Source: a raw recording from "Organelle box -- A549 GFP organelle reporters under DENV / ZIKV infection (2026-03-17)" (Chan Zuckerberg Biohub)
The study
Live human A549 lung adenocarcinoma cells, each well carrying one GFP-tagged organelle marker, were imaged in 3D on a spinning-disk confocal, uninfected or after addition of dengue or Zika virus.

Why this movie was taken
It is one of nine fields from dengue well C2 for this marker, part of a collection comparing organelles across conditions; Zika (D2) and uninfected (A2) fields share its layout and contrast. It was not chosen for its content. Left: GFP-tagged H2BC21, marking chromatin, as a maximum projection that may not span the cells' whole depth (gamma 0.7; brightest parts can saturate). Right: label-free phase, reconstructed from brightfield, one plane, so the panels need not show the same depth. Five frames, at 0, 6, 12, 18 and 24 h after the first; filming began a few hours after virus addition, exact delay and dose not given. Scale 0.353 µm per pixel. No channel reports which cells are infected. Cells can move, divide or detach unseen between frames. Bleaching, drift and focus are uncorrected; fields of one well may overlap and are not independent replicates.

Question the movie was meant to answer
Do nuclear number, chromatin appearance or cell shape and coverage change over 24 h in a dengue-exposed well, and how does this compare with the other conditions?

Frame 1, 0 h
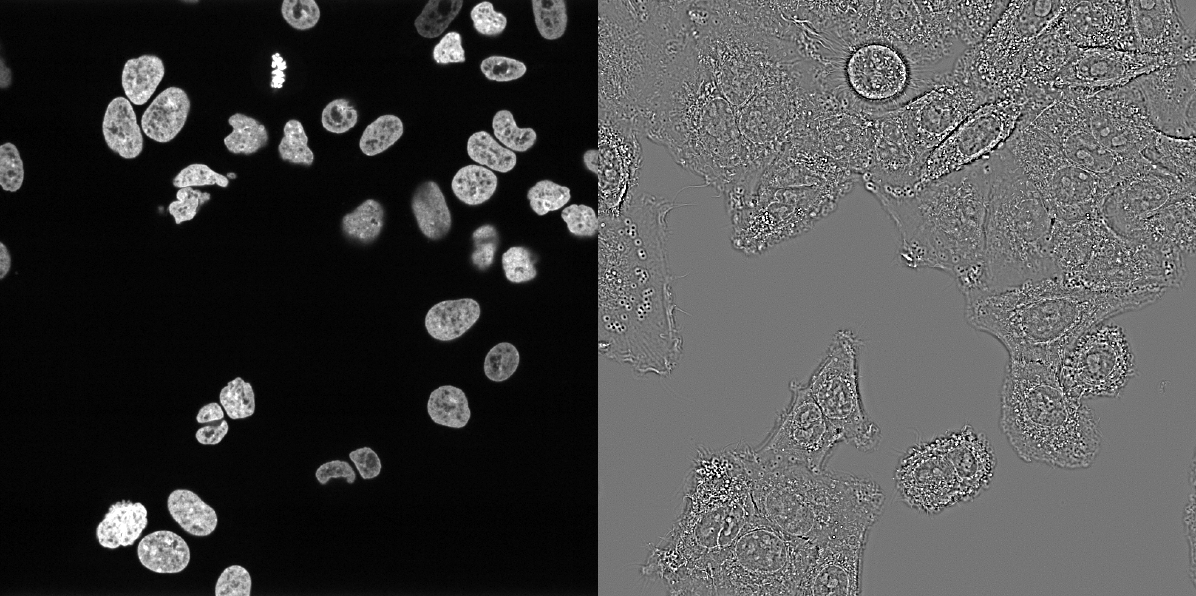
These A549 cells are a cancer-derived lung epithelium: flat, adherent and still dividing, they spread into sheets until neighbours limit them. H2BC21 is a core histone H2B, so the GFP tag sits in nucleosomes and reports how DNA is packed. Dengue, an RNA virus, replicates on ER membranes in the cytoplasm. Any chromatin change would therefore probably be indirect, through cell-cycle disturbance, stress or death, although in other work dengue capsid also enters nuclei and binds histones. The time course tests whether nuclear number, chromatin or cell spreading changes after exposure.

A few hours after virus addition, the population looks viable and cycling. The cells form spread patches separated by bare substrate, leaving room to grow or migrate. Most nuclei are in interphase, with finely textured chromatin around dark regions that are largely nucleoli. One rounded cell holds its chromosomes in a compact bar, a metaphase plate seen edge-on, and a bright, coarsely clumped nucleus in the lower patch may be entering prophase. Several nuclei are lobed, and one compact, isolated cell contains two small nuclei, either from a recent division or from binucleation. Such irregularities are common in A549 cells, so they cannot be assigned to dengue at this first time point.

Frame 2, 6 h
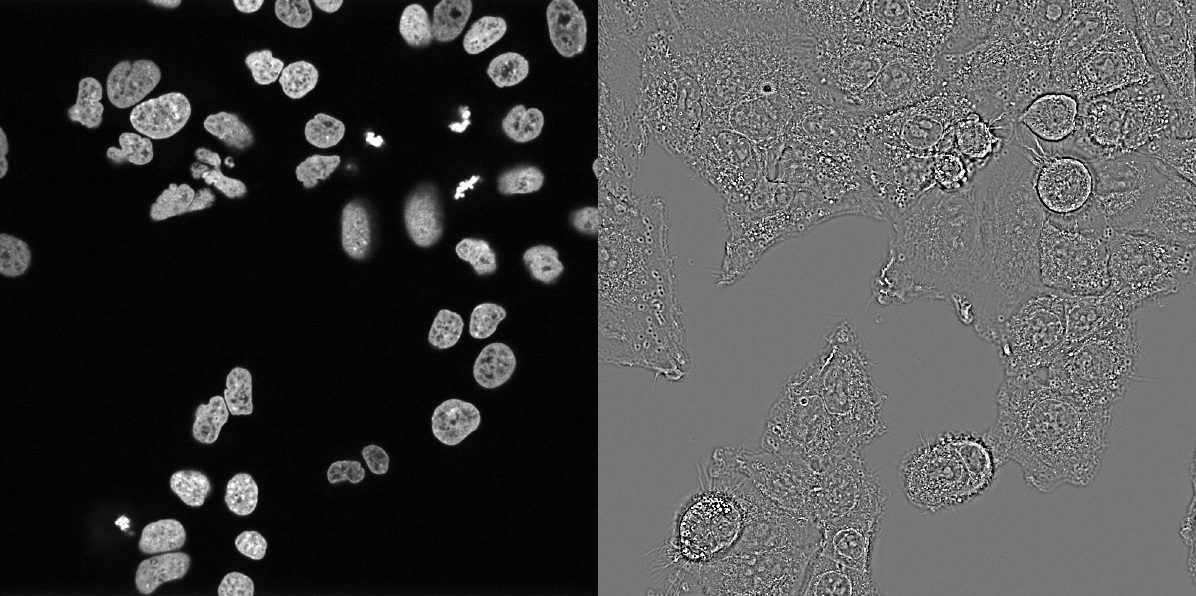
The population keeps cycling through the first 6 h, with no widespread death or loss of adhesion. The 0 h metaphase cell probably finished dividing: a pair of textured interphase nuclei now lies close by amid flat cells. One large nucleus down the right edge has given way to two smaller ones, and two nuclei of the lower patch to two close pairs, so at least four cells probably divided. Visible nuclei rise from about 40 to just over 50, although cells crossing the field edges also contribute.

New cells have condensed their chromosomes. One rounded cell carries a metaphase plate, its retraction fibres keeping contact with the substrate, and a pear-shaped neighbour holds a bent plate. Nearby, two small blebbing bodies each contain condensed chromatin, one sharp and one out of focus; late division and death both fit. In the lower patch, a rounded, granule-filled cell shows a small dense clump within a diffuse H2B haze, so most of its chromosomes probably lie outside the imaged depth. It may be the suspected prophase cell, although mitosis usually takes about an hour, so a delay, a wrong prophase call or a different cell remain possible.

The isolated pair of nuclei persists without a resolved boundary between them, leaving binucleation or two tightly apposed cells. Nothing here is specifically attributable to dengue.

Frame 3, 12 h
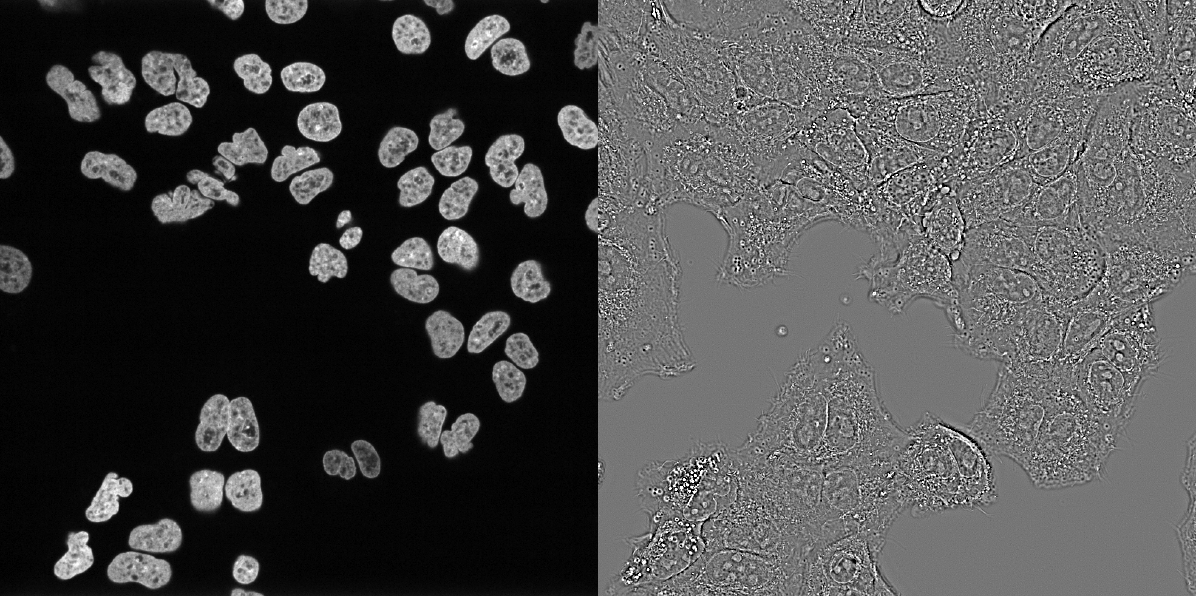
The cells pass through a wave of division in this interval. All four condensed chromatin clumps seen at 6 h are gone, and textured interphase nuclei crowd the region of the upper three. Lower down, one large nucleus gives way to a close pair in the same place, so at least one further cell probably divided. In the lower patch, two bright, lobed nuclei flank the site of the rounded cell. Both probable daughters carry coarse granules like those that filled it, and neither has fully flattened. This favours mitosis over death there.

Near the sheet's inner margin, a narrow, raised cell with surface blebs holds two very small nuclei, while the scalloped nucleus beside them belongs to a separate granular cell. Their chromatin is textured rather than uniformly dense, so abnormal exit from mitosis seems somewhat likelier than apoptosis, but neither parent was followed and parts of these nuclei may lie outside the imaged depth.

Visible nuclei rise from roughly 50 to nearly 60, aided perhaps by cells entering, and cells now cover about three-quarters of the field. The isolated pair of nuclei persists, and its cytoplasm now touches both the main sheet and the lower patch. Growth this far does not show that cells are uninfected, since dengue can replicate before visible damage.

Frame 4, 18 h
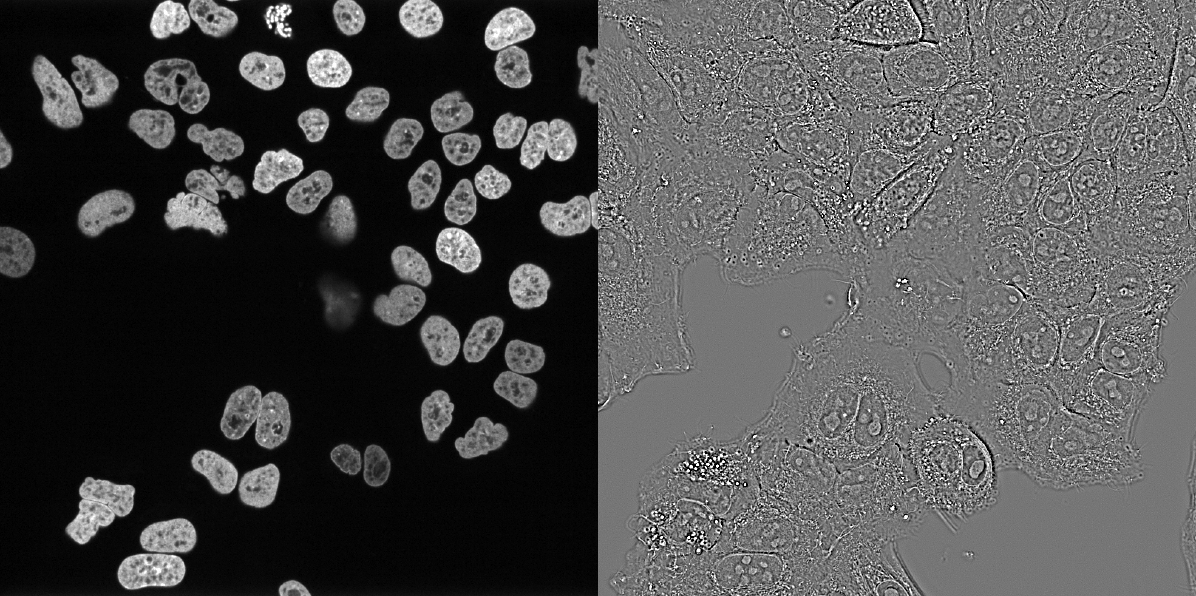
The cells have spread and migrated far enough to join the sheet directly to the lower patch. Thin lamellae now bridge most of the gap, leaving a small hole between them, and coverage has risen from about 75% to 82% of the field. Fusing fronts show that adhesion and motility remain largely intact, whatever the infection status.

Division is less evident: visible nuclei stay near 60, and most show textured interphase chromatin with clear nucleoli. At the top edge, one nucleus has resolved into many short, bright rods within a raised, sharply bordered cell that the field edge cuts off. Separate rods of similar size are what condensed chromosomes look like, so prometaphase is likelier than apoptotic fragmentation. The blebbing cell with two tiny nuclei is no longer recognisable. Two blurred nuclei near that site belong to smooth, flat cells and probably lie out of focus, as similar nuclei did there at 0 and 6 h, so missegregation cannot be tested.

The two probable daughters in the lower patch have flattened around irregular, touching nuclei and keep their coarse refractile granules. Granules already surrounded the bright nucleus there at 0 h and filled the rounded cell at 6 h, so this store was probably inherited rather than newly made. Lipid droplets or other vesicles are possible. In other work dengue drives lipid-droplet breakdown (PMC7662613), and only these two cells show such granules strongly, so they are no sign of infection.

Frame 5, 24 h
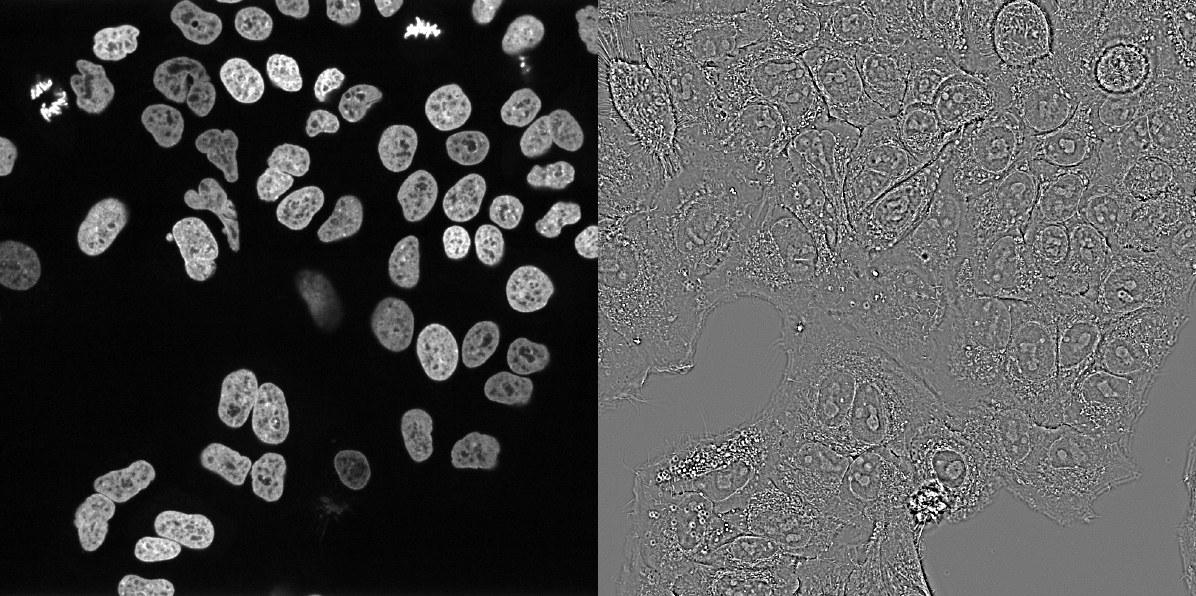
The population is still dividing and closing its gaps at 24 h, but one cell has probably died. A large bright nucleus gives way to two small bright ones in the same place, probably daughters, and the largest nucleus of the lower patch may also have divided. A rounded cell at the top edge carries a metaphase plate. Another, elongated on retraction fibres, holds two facing chromosome sets about 8 µm apart, probably in anaphase. The coarse 18 h clumps are gone without debris, favouring mitosis. Visible nuclei now slightly exceed 60, cells cover about 86% of the field, and lamellae have sealed the small hole.

Of the paired nuclei, the one with the prominent nucleolus survives. The other is replaced by a shrunken, granular body with faint, frayed H2B, which suggests death. Loss of one and survival of its partner favour two tightly apposed cells over one binucleate cell, although the dying cell could also be a neighbour.

A second rounded cell near the top shows only a few bright H2B fragments. Its smooth outline matches the mitotic cells, and the lower-patch cell that showed only a small clump at 6 h apparently went on to divide, so its chromosomes may mostly lie outside the imaged depth; death is the alternative.

Granules persist strongly in one lower-patch cell. Near the inner margin, nuclei are lobed and stretched but textured. Without an infection marker, these isolated changes cannot be attributed to dengue.

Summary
A549 cells adhere, migrate by spreading lamellae and divide. H2BC21 in nucleosomes reports how their chromatin is packed: textured around nucleoli in interphase, condensed in mitosis or death. Dengue replicates in the cytoplasm, so nuclear effects would probably be mostly indirect.

At 0 h about 40 nuclei were visible in separated patches, with one metaphase plate. By 6 h about 50 were visible; at least four cells had probably divided and four more sites held clearly condensed chromatin. By 12 h those clumps had gone and nearly 60 nuclei were present, consistent with completed divisions. At 18 h lamellae joined the main sheet directly to the lower patch, and one cell was probably in prometaphase. By 24 h slightly more than 60 nuclei were visible, the sheets had merged further, and two cells were clearly in mitosis. One cell had probably died; a second, rounded with faint H2B fragments, was either mitotic with its chromosomes outside the imaged depth or dying. Bare substrate remained. Six-hour gaps hide most divisions and deaths.

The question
Visible nuclei increased about 1.5-fold between 0 and 24 h, though cells crossing the edges contribute. Coverage rose throughout, from about 65% to 86% of the field, fastest between 6 and 18 h. Most interphase chromatin kept its texture and nucleoli in all five frames. Cell shape shifted toward a more continuous, crowded sheet. Probable death was rare.

The other fields examined allow only a rough comparison. Nuclei rose about 2-fold in a second field of the same dengue well, slightly more than 2-fold in two sparser uninfected fields, and 1.5- and 2-fold in two Zika fields. Coverage rose everywhere, by 14 to 30 percentage points, and interphase chromatin texture was similar in all. The low growth of this field is therefore no dengue signature: the same well contains faster growth, and starting density, edges and crowding differ. Lobed nuclei also occur in uninfected fields, and a granular corpse with broken chromatin in a Zika field. With one well per condition and no infection marker, a modest effect could be missed. In other work, A549 cells that were all dengue-infected still looked like uninfected ones at 28 h (PMC3966871), so normal appearance does not exclude infection.

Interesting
1. The paired nuclei may belong to two tightly apposed cells, one of which died. At 24 h only the nucleus with the prominent nucleolus remains, beside a granular corpse. One cell inside another is poorly supported: the oval outline is simply the rim of one nucleus, and the crescent nucleus at 0 h curves away from its partner, whereas in entosis the outer cell's nucleus is a crescent around the inner cell (PMC10907354). Confidence is moderate for death and low for arrangement. Membrane labels, 3D stacks and caspase reporters at short intervals would help.

2. Coarse granules in the lower patch probably pass through a lineage. Granules already surround the bright nucleus at 0 h, fill the rounded cell at 6 h and mark its probable daughters later, strongly in only one by 24 h. Confidence is moderate for inheritance and low for lipid; lipid and lysosome dyes with viral-antigen staining would test it.

3. Lobed nuclei near the inner margin, with small satellite bodies already at 0 h, could reflect faulty mitosis or mechanical squeezing. Deeper in the sheet, a nucleus deeply cleft at 12 h encloses a gap between its lobes at 18 and 24 h. Confidence is moderate for the shapes and low for the cause, and their presence at the first frame and in uninfected fields argues against a late dengue effect. Lamin imaging with frequent tracking would help.

